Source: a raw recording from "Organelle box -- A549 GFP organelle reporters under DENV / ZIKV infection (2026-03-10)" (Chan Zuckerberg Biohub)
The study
Live A549 human lung adenocarcinoma cells, each well carrying one GFP-tagged organelle marker, were imaged in 3D on a spinning-disk confocal every 6 h, either uninfected (two wells) or infected with Dengue or Zika virus.

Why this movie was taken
It is one of 16 Dengue fields with the G3BP1 marker, in a collection made to follow organelle reporters under infection; Zika (16 fields) and uninfected (29 fields) movies share its layout and fixed contrast. Nobody chose it for what it shows, and it may be uneventful. Left: GFP-tagged G3BP1, a marker for stress granules, as a maximum projection that may not span the cells' whole depth (gamma 0.7; the brightest parts can saturate). Right: label-free phase of the same field, one plane. There are only 4 frames, at 0, 6, 12 and 18 h after the first; filming began a few hours after virus was added, exact delay and dose not given. Scale 0.353 µm per pixel, each panel about 210 µm wide. No channel reports which cells are infected. Cells can move, divide or detach unseen between frames. Bleaching, drift and focus are uncorrected. Fields of one well may overlap and are not independent replicates.

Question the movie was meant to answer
Does the distribution or brightness of GFP-G3BP1, or the cells' shape or number, change over 18 h in a Dengue-infected well, and if so, in which cells and when?

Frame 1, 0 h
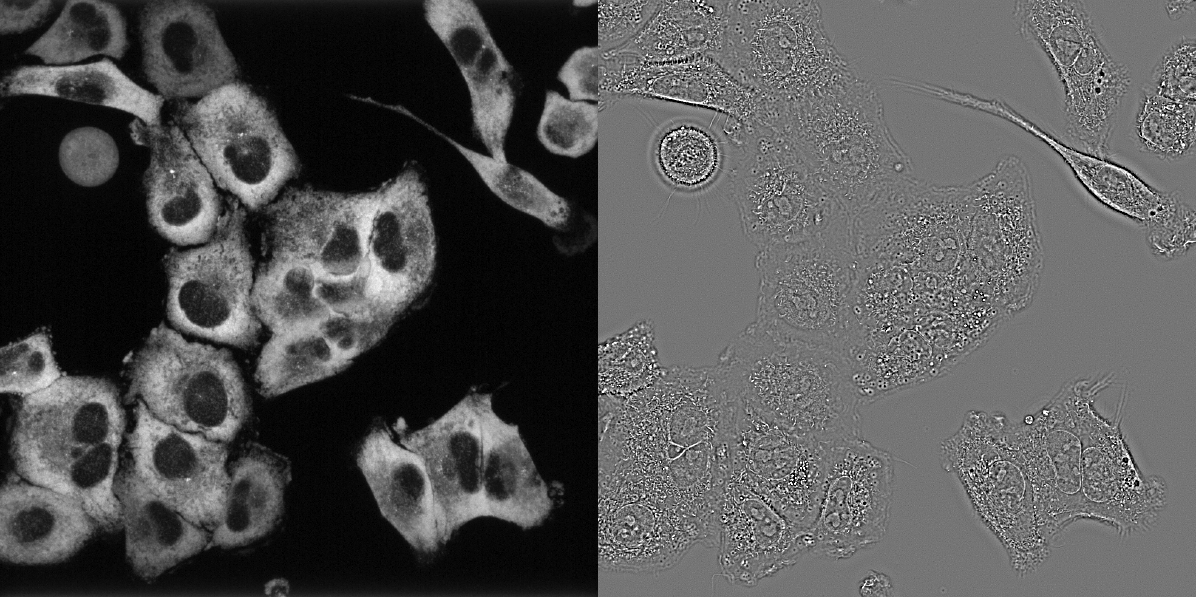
G3BP1 is a cytoplasmic RNA-binding protein, and its GFP fusion here reports whether these A549 cells are assembling stress granules. In unstressed cells G3BP1 is dispersed. When stress kinases such as PKR phosphorylate eIF2α, initiation stalls, mRNA runs off polysomes, and G3BP1 binds the exposed RNA and condenses with it into granules. Dengue makes double-stranded RNA intermediates that PKR could sense, but it replicates inside ER-derived membranes, and other work shows that flaviviruses often block granule assembly. The movie can therefore test whether G3BP1 condenses, stays dispersed or changes in amount, and whether cells survive.

At this point the cells look largely unstressed: G3BP1 fills the cytoplasm and is mostly excluded from nuclei. Two neighbouring cells hold a few tiny bright puncta near the nucleus, too few and small to indicate a full stress-granule response; they may be minor condensates or aggregates. Most cells are spread in cohesive islands, while one spindle-shaped cell trails a long process, probably while migrating. One isolated cell is spherical, with G3BP1 throughout and no dark nucleus, and fine fibres radiate from it in phase. It is probably in mitosis, its nuclear envelope dismantled, rather than dying. Nothing yet identifies infected cells.

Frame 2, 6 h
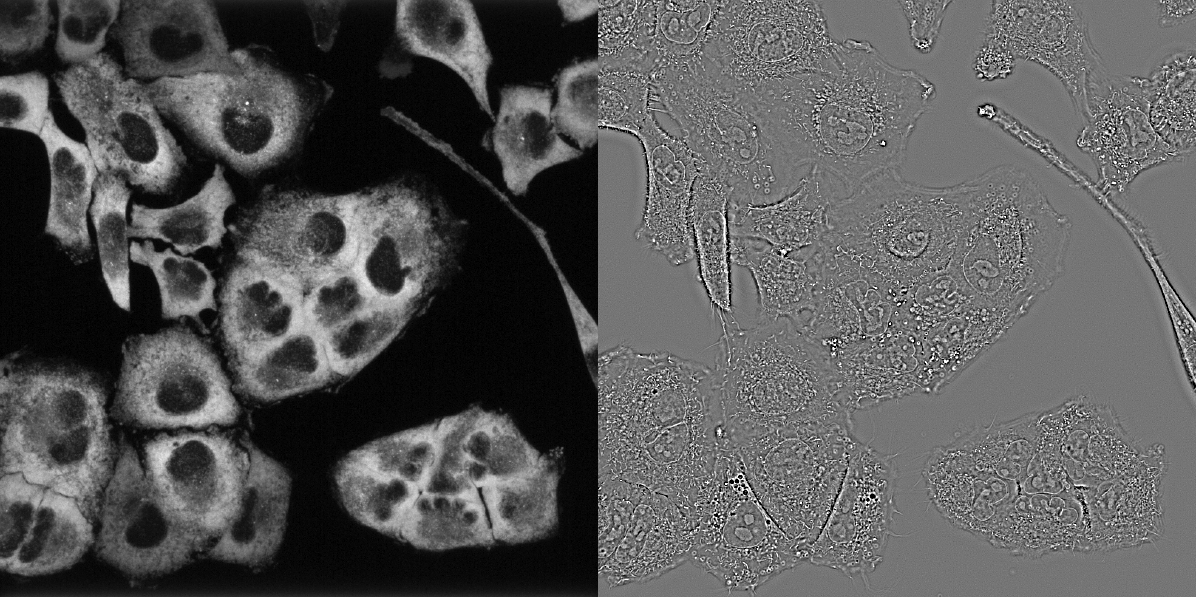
The cells kept growing and moving, with no field-wide stress-granule response. G3BP1 remains dispersed through the cytoplasm at broadly similar brightness, so any infection here has not triggered widespread condensation. In one upper cell, the few perinuclear puncta have given way to one brighter spot with fainter specks, while its neighbour's bright spot has faded. Uninfected cells of this line also carry single specks, so these may be ordinary small condensates turning over and do not by themselves show translational arrest.

The lower-right island has gone from three cells to about six, and two small adjacent cells occupy the place of one larger cell in the central chain; both changes probably reflect divisions between frames. The island's new nuclei are scalloped, with lobes arched around a zone of cytoplasm that holds less G3BP1. Such a zone could be the crowded membranes of the cell centre, or viral replication membranes. Lobed nuclei also occur in uninfected A549 cells, so the shape does not mark infection. The spherical cell is gone. Two narrow cells nearby could be its daughters, which would fit mitosis, but detachment cannot be excluded. The spindle-shaped cell has probably migrated mostly out of view, drawing out its trailing process. Two lower cells show more conspicuous round vesicles in phase, possibly lipid droplets or vacuoles, but these do not identify infection.

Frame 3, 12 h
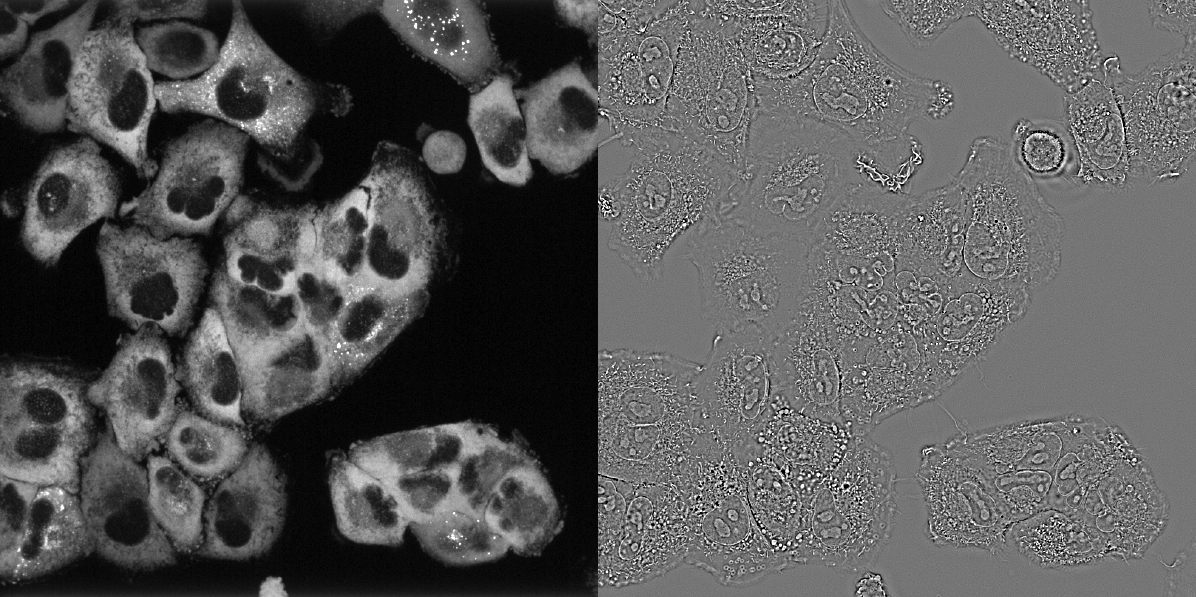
A minority of cells have now begun condensing G3BP1 into stress-granule-like foci, so the field-wide quiet of the first 6 h has broken. About five cells, scattered from the top edge to the central and both lower islands, carry many bright cytoplasmic puncta. The cell at the upper right holds large, round granules, while the upper cell with the earlier perinuclear specks is filled with small ones. Their neighbours keep G3BP1 dispersed, which argues for a cell-by-cell trigger rather than a shock to the whole well. Three uninfected fields show only single specks at this time, so the granules are unlikely to come from imaging or from the reporter alone. One possible cause is that dsRNA has crossed the PKR threshold in some infected cells, but neither infection nor eIF2α phosphorylation is read out, and other stress remains possible.

In the upper-left cell of the central island, G3BP1 has also gathered into a smooth, rounded patch beside the lobed nucleus, brighter than the thin cytoplasm around it and without distinct granules. It could be a local enrichment at the cell centre or simply a thicker part of the cell.

The granule-bearing cells remain attached and mostly spread. A small, spherical cell with uniform G3BP1 now sits alone near the upper right; it could be mitotic or detaching.

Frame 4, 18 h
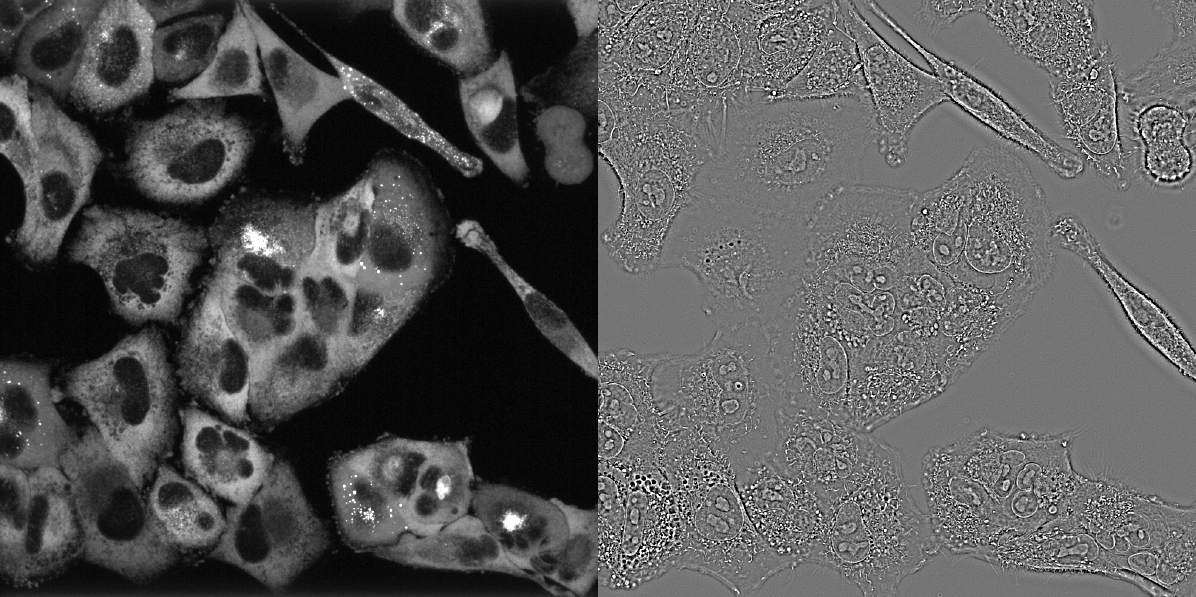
G3BP1 condensation has spread to about a dozen cells and changed form: in several it now gathers into dense masses beside the nucleus. In the upper-left cell of the central island, a saturated cluster of fine specks now occupies the place of the smooth patch seen at 12 h against its lobed nucleus; two lower-right cells carry similar masses. The upper-right cell's large round granules have given way to finer specks between its nuclei. In the cell just below it, the zone cupped by the nucleus, poorer in G3BP1 than the cytoplasm at 12 h, is now a smooth body that is the brightest part of the cell. Masses in this position fit classical scattered stress granules less well. Flaviviruses gather ER into perinuclear replication compartments (PMC10754076), and Zika and West Nile viruses induce aggresomes in A549 cells (PMC13288479). G3BP1 could be joining either, since dengue's subgenomic RNA binds it (PMC4081823), but no viral marker is shown.

Condensation also reverses. The lower-left cell that was full of puncta at 12 h has lost nearly all of them and filled with round vesicles, while its binucleate neighbour has gained puncta, as has the right-hand cell of the central island. A punctate spindle-shaped cell near the top may be the earlier punctate upper cell, now narrowed. Two central-left cells keep G3BP1 dispersed around many small round exclusions, probably vacuoles or lipid droplets. Most cells remain attached, and a dumbbell-shaped cell at the right edge is probably completing division, so there is no widespread death. Infection status remains unknown.

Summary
G3BP1 is a cytoplasmic RNA-binding protein that condenses with untranslated mRNA when eIF2α phosphorylation halts initiation. Dengue dsRNA could trigger this through PKR, although dengue and Zika viruses suppress granules in other work (PMC5225315). Here G3BP1 was dispersed in almost all cells at 0 h, apart from a few perinuclear specks. At 6 h it was still dispersed, while islands rearranged and some cells probably divided; one island went from three cells to about six. By 12 h about five scattered cells held many bright puncta, from fine specks to large round granules, beside neighbours without any. By 18 h about a dozen cells were affected, and several had gathered G3BP1 into dense juxtanuclear masses, in two cells on or in a zone already distinct at 12 h. At least one cell lost nearly all its puncta between 12 and 18 h, so the response is reversible in single cells. Stress granules, aggresome-like bodies, or recruitment to viral replication sites could each contribute. Most cells stayed attached, and rounded or dumbbell-shaped cells were few and probably mitotic. The response was asynchronous and cell-by-cell, without widespread death by 18 h.

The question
Partly answered. G3BP1's distribution changes in a growing minority of cells: the 0 and 6 h frames show almost none, 12 h shows multi-punctate cells, and 18 h adds dense juxtanuclear clusters, while one lower-left cell clears. Affected cells lie in the central island, the lower islands and near the top edge. Local brightness rises in the foci, some of which saturate. The typical cell signal falls by about a fifth over 18 h, but three uninfected fields fall by about 13 to 17%, so bleaching or thinning could explain most of it. Cell-covered area rises from about 43% to 54% and cell number rises modestly, with cells also crossing the edges; shapes vary without general rounding. The three uninfected fields showed only isolated specks for 18 h, whereas another Dengue field and a Zika field held multi-punctate cells from 6 h. Condensation therefore probably goes with infection, although wells are few, infected cells are unmarked, and onset is known only to within 6 h.

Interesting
1. Scalloped or kidney-shaped nuclei cup a juxtanuclear zone. Some are indented at 0 h, the lower-right island becomes scalloped at 6 h, and uninfected fields contain lobed nuclei in similar proportion, so the shape alone is not a sign of infection. Viral replication membranes could still deepen it, because dengue and Zika viruses gather ER beside the nucleus (PMC10754076). Confidence is moderate for the shapes and low for a viral cause. Stain lamin, dsRNA and NS3.

2. Dense G3BP1 masses sit beside nuclei at 18 h, and one cell below the upper-right granular cell holds a smooth bright body where the zone had been G3BP1-poor at 12 h. These may be different assemblies, though maximum projection could stack separate granules. Confidence is moderate for the difference. Test with TIA1, vimentin, ubiquitin and viral RNA FISH, plus cycloheximide, nocodazole and FRAP.

3. One lower-left cell exchanges its 12 h puncta for dispersed G3BP1 and many round vesicles by 18 h. It could have recovered translation, or cleared granules through VCP, which helps flaviviruses disassemble them in other work (PMC8857493). Vesicles also fill cells never seen with puncta, so the link may be chance. Confidence is high for the loss and low for the cause. Test with frequent imaging, p-eIF2α, BODIPY, LAMP1 and NS3 staining.

